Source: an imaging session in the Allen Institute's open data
# Familiar pictures set the level of VIP cell activity across four visual areas, and the response to a missing one depends on running

VIP interneurons are often described as broadcasters of arousal that care little about what the eye sees. In this mouse they cared a great deal. Eight well-learned photographs held them at different levels of activity, nearly three times higher for some pictures than for others, and four visual areas largely agreed on the order. The picture explained more of their fluorescence from one series of flashes to the next than running and pupil size together.

Running mattered in another way. When an expected picture failed to appear, the cells produced a large ramp of activity, but this response was three to four times smaller if the mouse had slowed or stopped. A handful of deeper cells in primary visual cortex kept responding strongly while she paused to lick.

## The circuit and the experiment

VIP cells are inhibitory neurons named for the vasoactive intestinal peptide they make. Other work has shown that they mainly inhibit somatostatin (SST) interneurons, which in turn inhibit pyramidal cells (Pfeffer et al., 2013). Active VIP cells can therefore release the local circuit from inhibition. They are recruited by locomotion (Fu et al., 2014), and they are inhibited by SST cells and suppressed by high-contrast patterns (Millman et al., 2020).

The recording comes from one five-month-old female mouse whose VIP cells carried the calcium indicator GCaMP6f. Sixty-eight cells were imaged together, about 11 times a second: 24 in primary visual cortex (V1) and 17, 17 and 10 in the lateral (LM), anterolateral (AL) and anteromedial (AM) areas. Most lay 167–189 µm deep. Five in V1 and five in AL lay at 283 µm. Ten of the 68 may be dendrites rather than cell bodies, and the main results hold without them.

For an hour a picture flashed for 0.25 s every 0.75 s, with grey in between. The same picture repeated in a series, typically for about 10 s, and the mouse earned water by licking when it changed. On 193 occasions a flash was omitted. Five minutes of grey screen came before and after the task, and a short film ended the session.

The mouse had seen these pictures in 14 earlier sessions. She caught 64% of changes, typically in 0.40 s, and licked at 21% of sham changes. She ran for 79% of the task, and her median speed was 22 cm/s.

Activity is given as fluorescence above a cell's resting level (% ΔF/F), and differences as percentage points. "Inferred firing" is an estimate with the slow decay of the calcium signal removed; it misses small events.

## 1. Each picture sets a level, and four areas share it

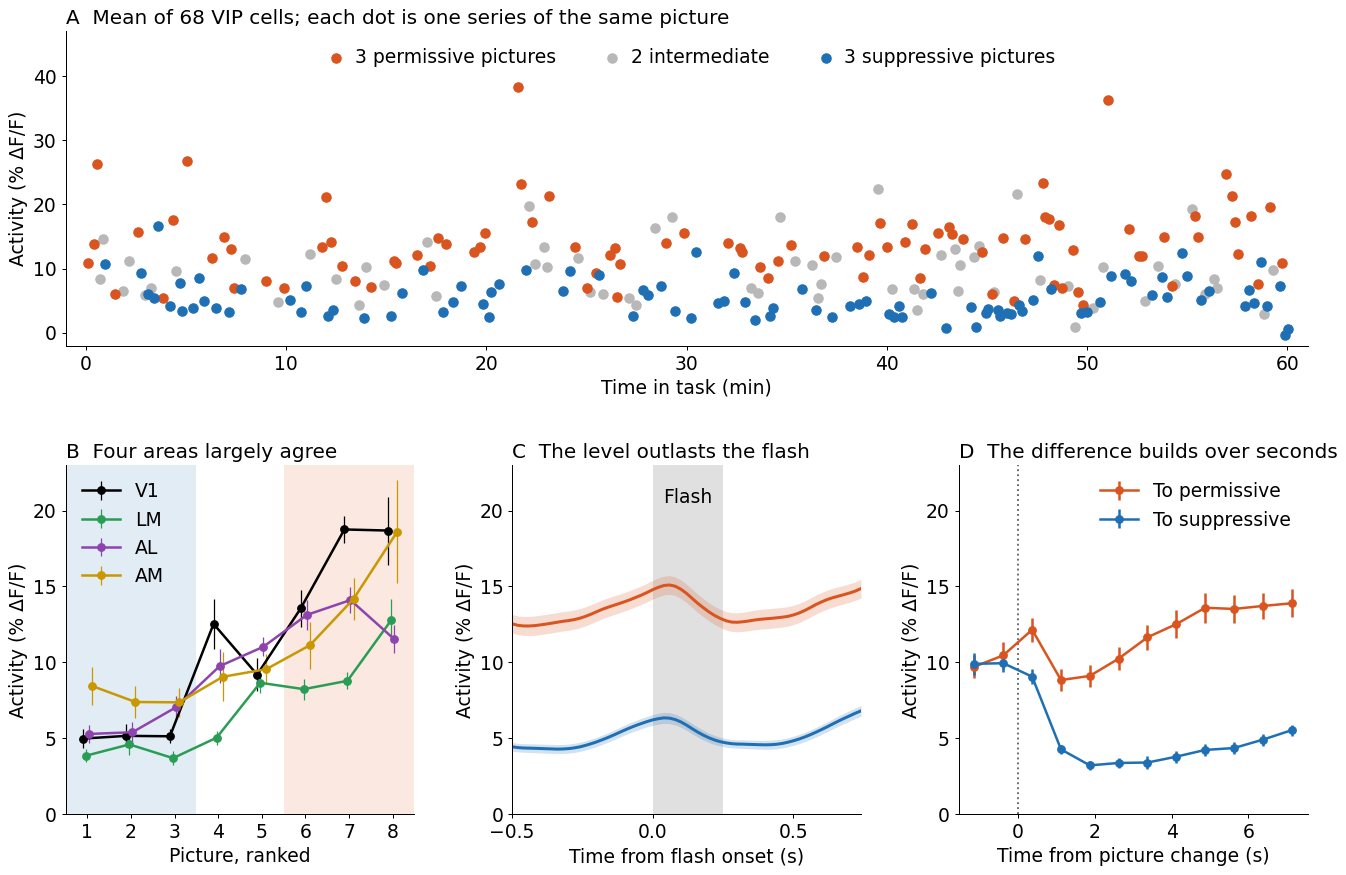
Mean VIP activity ranged from 5.3% under the least effective picture to 15.4% under the most effective (panels A and B; error bars and bands in all figures are standard errors). Three pictures, called suppressive here, held the population at 5.4%. Three permissive pictures left it at 13.9%. The picture accounted for 40% of the variance among 249 series, against 3% by chance and 15% for running speed and pupil size together.

Arousal still counted. The two highest series in panel A were also the two with the greatest pupil dilation. In inferred firing, which weights such surges heavily, speed and pupil explained about as much as the picture (25% against 21%).

Nearly every cell took part. With the pictures grouped on the first half hour alone, 66 of 68 cells were more active under the permissive group in the second half hour. Over the whole task the ratio was 3.3 in V1, 2.5 in LM, 2.2 in AL and 1.9 in AM. The areas' profiles across the eight pictures correlated at 0.68 to 0.92.

The pictures did not act by changing running or pupil size. The mouse ran at 24 cm/s under both groups, and her pupil diameter differed by 1%. The difference in activity survived in the few series when she stood still. Gaze, brain movement, slow drift and fluorescence from surrounding tissue did not explain it either.

Individual cells added preferences of their own. The pattern of fluorescence across cells, which still carries the preceding flashes, identified the picture from the last quarter second of a grey gap 71% of the time in held-out series, where chance is 12.5%. The population mean alone managed 22%.

One possible source of the shared level is input that pools over many pyramidal cells, and so reflects a broad property of the picture such as its contrast. The pictures were not available for measurement, so that property remains unidentified.

## 2. The pictures act mostly by holding the cells down

No picture raised the population above its level on the blank screen before and after the task. During running, and measured from their resting level in the task, the cells averaged about 20% on grey, 13.1% under permissive pictures and 6.2% under suppressive ones. Inferred firing under the two groups was 64% and 28% of its grey-screen value.

Timing points the same way. Inferred firing was lowest 0.2 s after a flash began and climbed fourfold before the next one. Thirty-one cells fired reliably more late in the gap than during the flash, and none did the reverse. This rhythm is the known behaviour of VIP cells viewing familiar pictures (Garrett et al., 2020). What this session adds is how much the depth of the suppression varies. The two groups of pictures differed about fivefold in inferred firing at the trough, and still nearly twofold at the end of the gap. In fluorescence, the difference between pictures was much larger than the ripple made by each flash (panel C).

After a change, the gap in fluorescence between the groups grew from 3 points on the first flash to 9 points about 5 s later (panel D), then settled near 6. This need not imply a long memory. Inferred firing differed from the first flash onward and kept no detectable trace of the previous picture. Accumulating calcium and recovery from the pause to drink probably supply much of the slow growth.

A plausible mechanism is that each flash recruits SST cells, more strongly for some pictures, and that the VIP cells have not fully recovered half a second later. SST cells were not recorded, and a loss of excitation could look the same.

## 3. The ramp during an omission depends on running

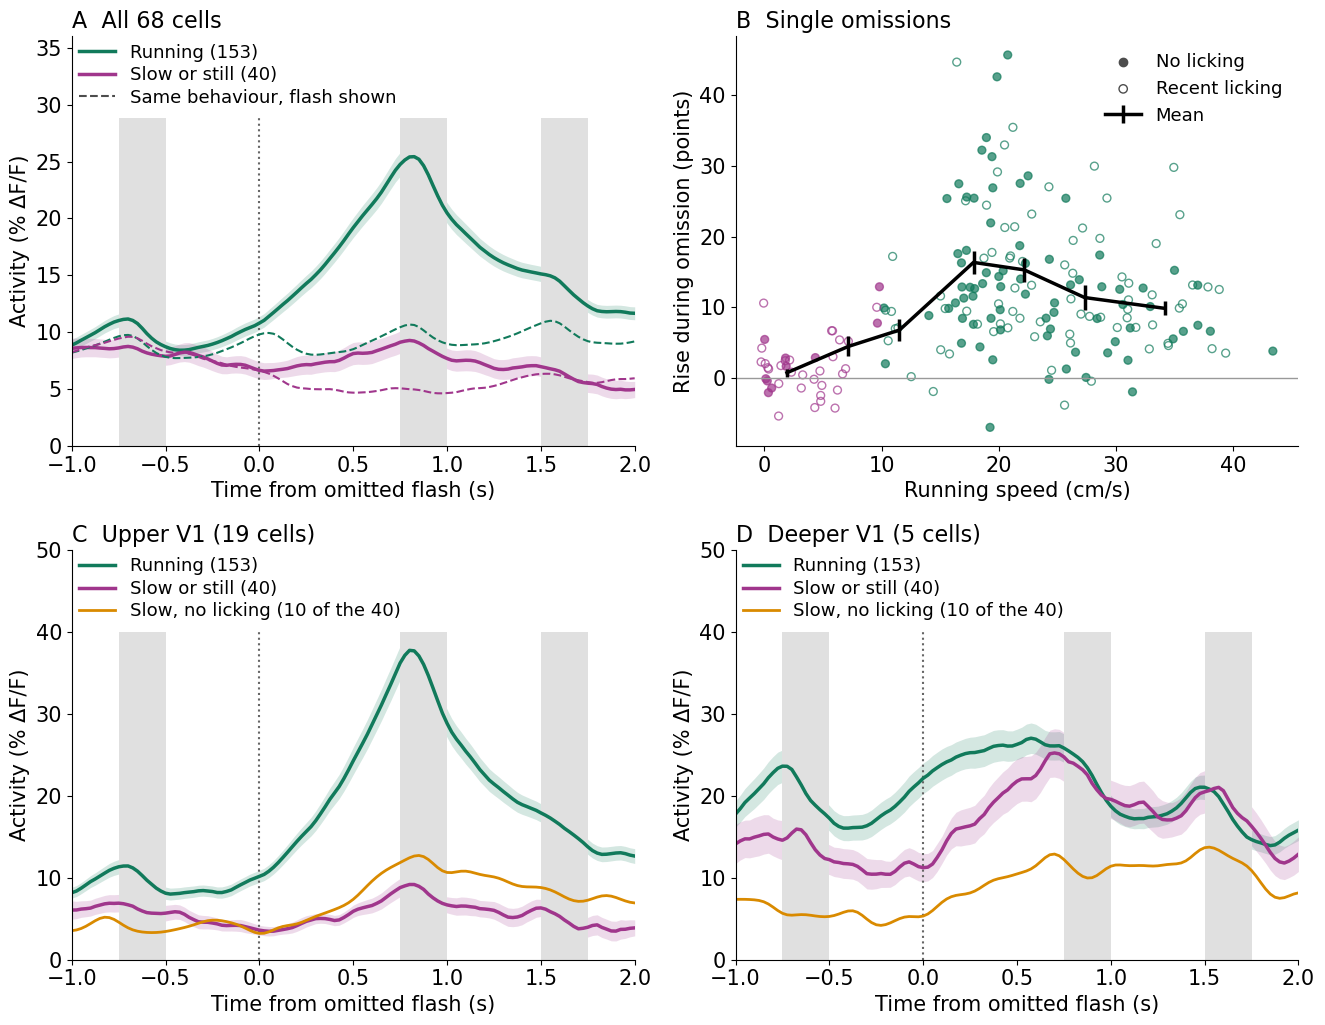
When a flash was omitted, 55 of the 68 cells increased their activity. Inferred firing kept climbing to 4.4 times the peak of an ordinary gap. It fell by half within about 0.1 s of the picture's return.

The population rose by 12.8 points in the 153 omissions when the mouse ran at 10 cm/s or more, and by 1.8 points in the 40 when she was slower or still (panel A; grey bars mark flashes). Sixty cells showed the larger ramp during running. In a pause, however, activity was already falling. Compared with ordinary flashes during matching behaviour (dashed lines), an omission added 12.4 points during running and 3.6 when she was slow. Ramps therefore persist without running, as reported in other mice (Garrett et al., 2020).

The ramp grew with speed only up to a point (panel B). It measured 7 points at 10–15 cm/s, 16 at 15–25 cm/s and 10 above 30 cm/s.

Half of the slow omissions came just after a reward, but drinking was not the whole cause. With no lick in the preceding 3 s, the ramp was 13.1 points while running and 2.8 while slow, although only ten slow omissions qualified. Pupil size was the same in the two states.

The running ramp measured 12.6 points if another omission had occurred within the last 4.5 s and 12.8 if not. It varied between 9 and 18 points across quarter hours, with no steady decline, and it was still 10.1 points when the mouse had not licked for 20 s. For the whole population it was about equal after permissive and suppressive pictures, at 12.6 and 12.0 points.

Running may supply an excitation that each flash interrupts and a missing flash exposes. Electrical recordings in the same task likewise found that visual cortical firing ramps straight through the moment of omission (Nitzan and Buzsáki, 2025). But the cells did more than return to their blank-screen level: late in a running omission, inferred firing was nearly four times its average during running on grey. This overshoot could be a rebound from suppression, or a prediction signal that itself depends on running.

## 4. Five deeper V1 cells follow different rules

The 19 upper V1 cells were specialists for long gaps (panel C above). Their fluorescence rose only 2.6 points in an ordinary gap, but an omission multiplied their peak inferred firing ninefold. Their ramp collapsed from 23 points during running to 4 points without it.

The five cells imaged about 100 µm below them recovered sooner (panel D). They rose 6.4 points in an ordinary gap, and an omission multiplied their peak firing by only 1.3. They reached about 25% by the end of an omission in both running and slow periods. Because they started lower when she was slow, their rise was actually larger then, 12 points against 5. That strong response came from pauses with licking; in the ten without, they reached only 12%.

Their running ramp also depended on the picture, at 10 points after suppressive ones and 1 after permissive ones, while upper V1 leaned the other way (20 and 25). And they fired half as much on a grey screen as in the task, whereas the upper cells fired 2.5 times as much.

This is not a general rule about depth. The five equally deep cells in AL behaved like upper V1, with ramps of 19 points running and 3 points slow. Two cells supplied most of the deep group's quick recovery, and two upper cells recovered just as quickly.

Molecular subtypes of cortical interneurons are known to differ in how they follow behavioural state (Bugeon et al., 2022). One guess is that the deeper V1 group contains a subtype that rebounds quickly after each picture and needs less help from running. Five cells in one field of view can only suggest this.

## 5. Reward is followed by quiet, only partly because the mouse stops

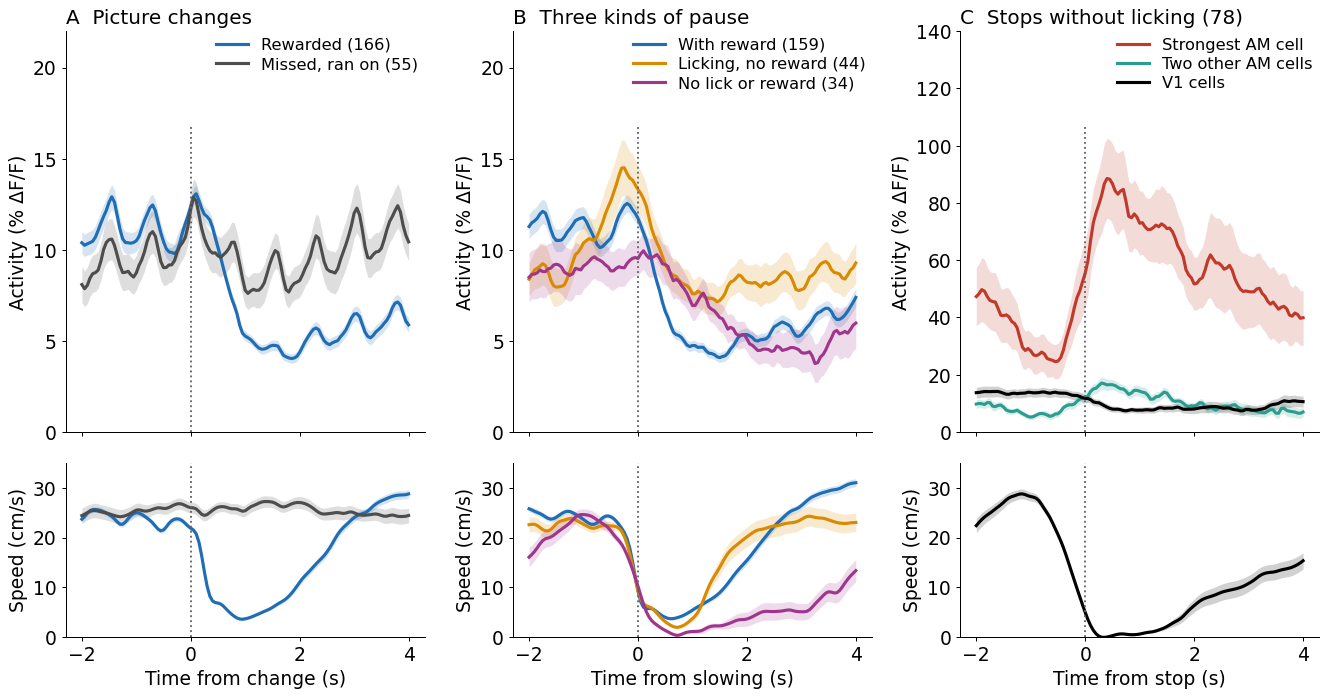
Reward activates most VIP cells across the cortex in mice learning an auditory task (Szadai et al., 2022). Here the opposite happened. Two seconds after a rewarded change, activity had fallen from 11.1% to 4.8%, and it was lower in 63 of 68 cells (panel A). Sixteen cells, mostly in LM and AM, rose briefly around the change and the first lick, but only two were reliably raised in the second after the water arrived. When she missed a change and ran on, activity barely moved, from 9.7% to 9.3%.

Stopping explains part of the fall (panel B). The mouse slowed from 23 to under 5 cm/s to drink. When she stopped without licking or reward, activity sank from 9.1% to 5.2%, but those stops were longer and the fall was slower. When she paused to lick and got nothing, she slowed as sharply as for a reward, yet activity fell only 2.4 points, against 6.1 with water. Drinking, or the picture change that comes with it, seems to add to the loss of locomotor drive. A practised animal that expects its reward may lack the activation seen during learning.

A few cells broke ranks. Across 78 stops without licking, taken from the whole session, three AM cells became consistently more active as the mouse halted, while V1 activity was falling (panel C). One rose by 48 points, the others by 13 and 4. They may receive a signal about braking or posture, but that is a guess.

VIP activity said little about her decisions. It was slightly higher before hits than before misses, ranking a random pair correctly 61% of the time. That fell to 52% once picture, speed, pupil and time in the session were allowed for. She licked at 28% of flashes that followed an omission, against 9% of ordinary ones, yet the ramp was not reliably larger before those licks.

## 6. Rare large events ride on a graded level

The typical cell produced only 1.5 large calcium transients a minute during the task, and the middle half of the cells produced between 0.9 and 3.1. A typical transient reached about 60% ΔF/F and lasted just under a second at half height. Seven cells supplied 43% of all inferred firing.

In one flash cycle, a detectable event occurred in 2.7% of cells under a suppressive picture and 5.1% under a permissive one. During an omission with the mouse running, 19% of cells had one, and these supplied most of the ramp. Omissions made up 4% of flash cycles but held 20% of the inferred firing in the task, and 35% in upper V1.

Calcium imaging misses many isolated spikes, so these events are probably bursts, but they are not the whole signal. In stretches with no detected event, cells were still twice as active under permissive pictures (7.3% against 3.5%), which is half of the full difference. The picture probably shifts ongoing firing in a graded way, with only the peaks large enough to count as events.

## 7. Without pictures, the cells keep their partners

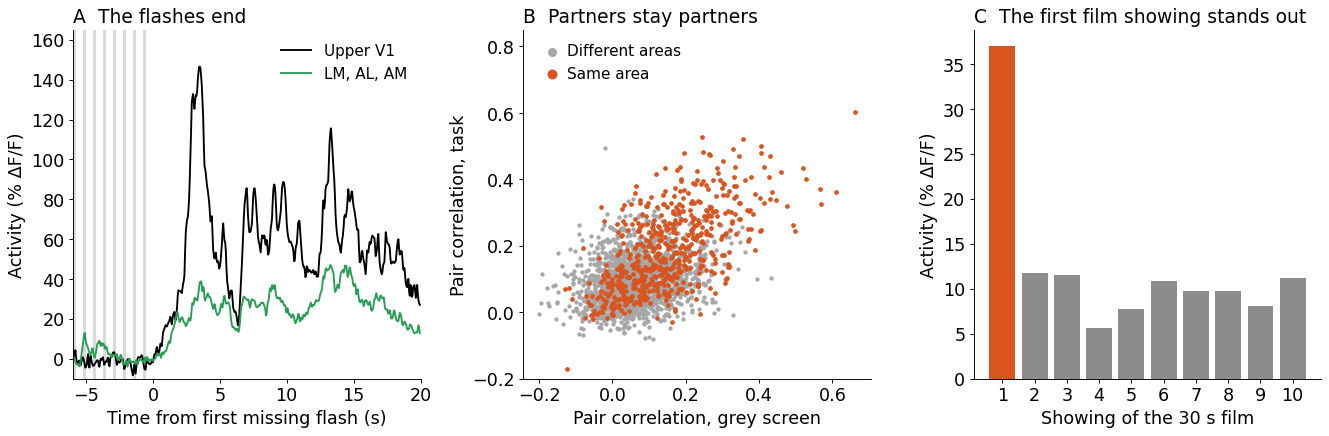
The end of the task amounted to an omission that never ended (panel A). Upper V1 cells climbed for 3.5 s and peaked at 147%, about four times the level they reached in a typical running omission. Measured from its resting level in the task, the whole population averaged 34% over the first half minute and settled near 18% after two minutes. An ordinary omission may show only the start of a longer release. But this happened once, the mouse had just begun to run, and the largest single omissions came close to the same peak.

On the grey screen, the cells fluctuated together beyond what running and pupil explained. Pairs in the same area correlated at 0.15 and pairs in different areas at 0.06, or 0.12 and 0.05 with background fluorescence fully subtracted. Cell bodies less than 75 µm apart correlated at 0.26, and those more than 250 µm apart in the same field at 0.09.

The same pairs fluctuated together during the task (panel B). The pattern of pair correlations on grey matched the task pattern at 0.51, where merely sharing a field of view would give 0.23. It matched the pattern during omissions at 0.44, but similarity of picture preference at only 0.13. Two organisations seem to overlap: the picture moves VIP cells together across areas, while local input or coupling may decide which neighbours fluctuate together.

The film gave one more sign that context matters (panel C). Its first 30 s showing drove the population to 37%, against 9.6% for the other nine, and the contrast held when only running periods were compared. Novel pictures are known to excite VIP cells (Garrett et al., 2020), though this film routinely ends such sessions and was probably not new to her. The abrupt end of five minutes of grey may have acted like novelty, or simply startled the mouse. Either way, visual input does not always suppress these cells.

## What this suggests about the circuit

In this one mouse, three things stood out in shaping VIP activity: which familiar picture had just appeared, how long ago it appeared, and whether she was running. The simplest account is a contest between locomotor excitation and a picture-dependent suppression, with an overshoot when the suppression lifts.

If these cells disinhibit pyramidal neurons as they do in other experiments, then four visual areas receive roughly two to three times as much of this signal under some scenes as under others. They receive far more when a moving animal is briefly left with nothing to see. That would suit a circuit that raises its sensitivity when visual input is weak, as Millman and colleagues proposed for V1. Recording SST and pyramidal cells under the same eight pictures would test the idea: SST cells should rank the pictures in the opposite order.

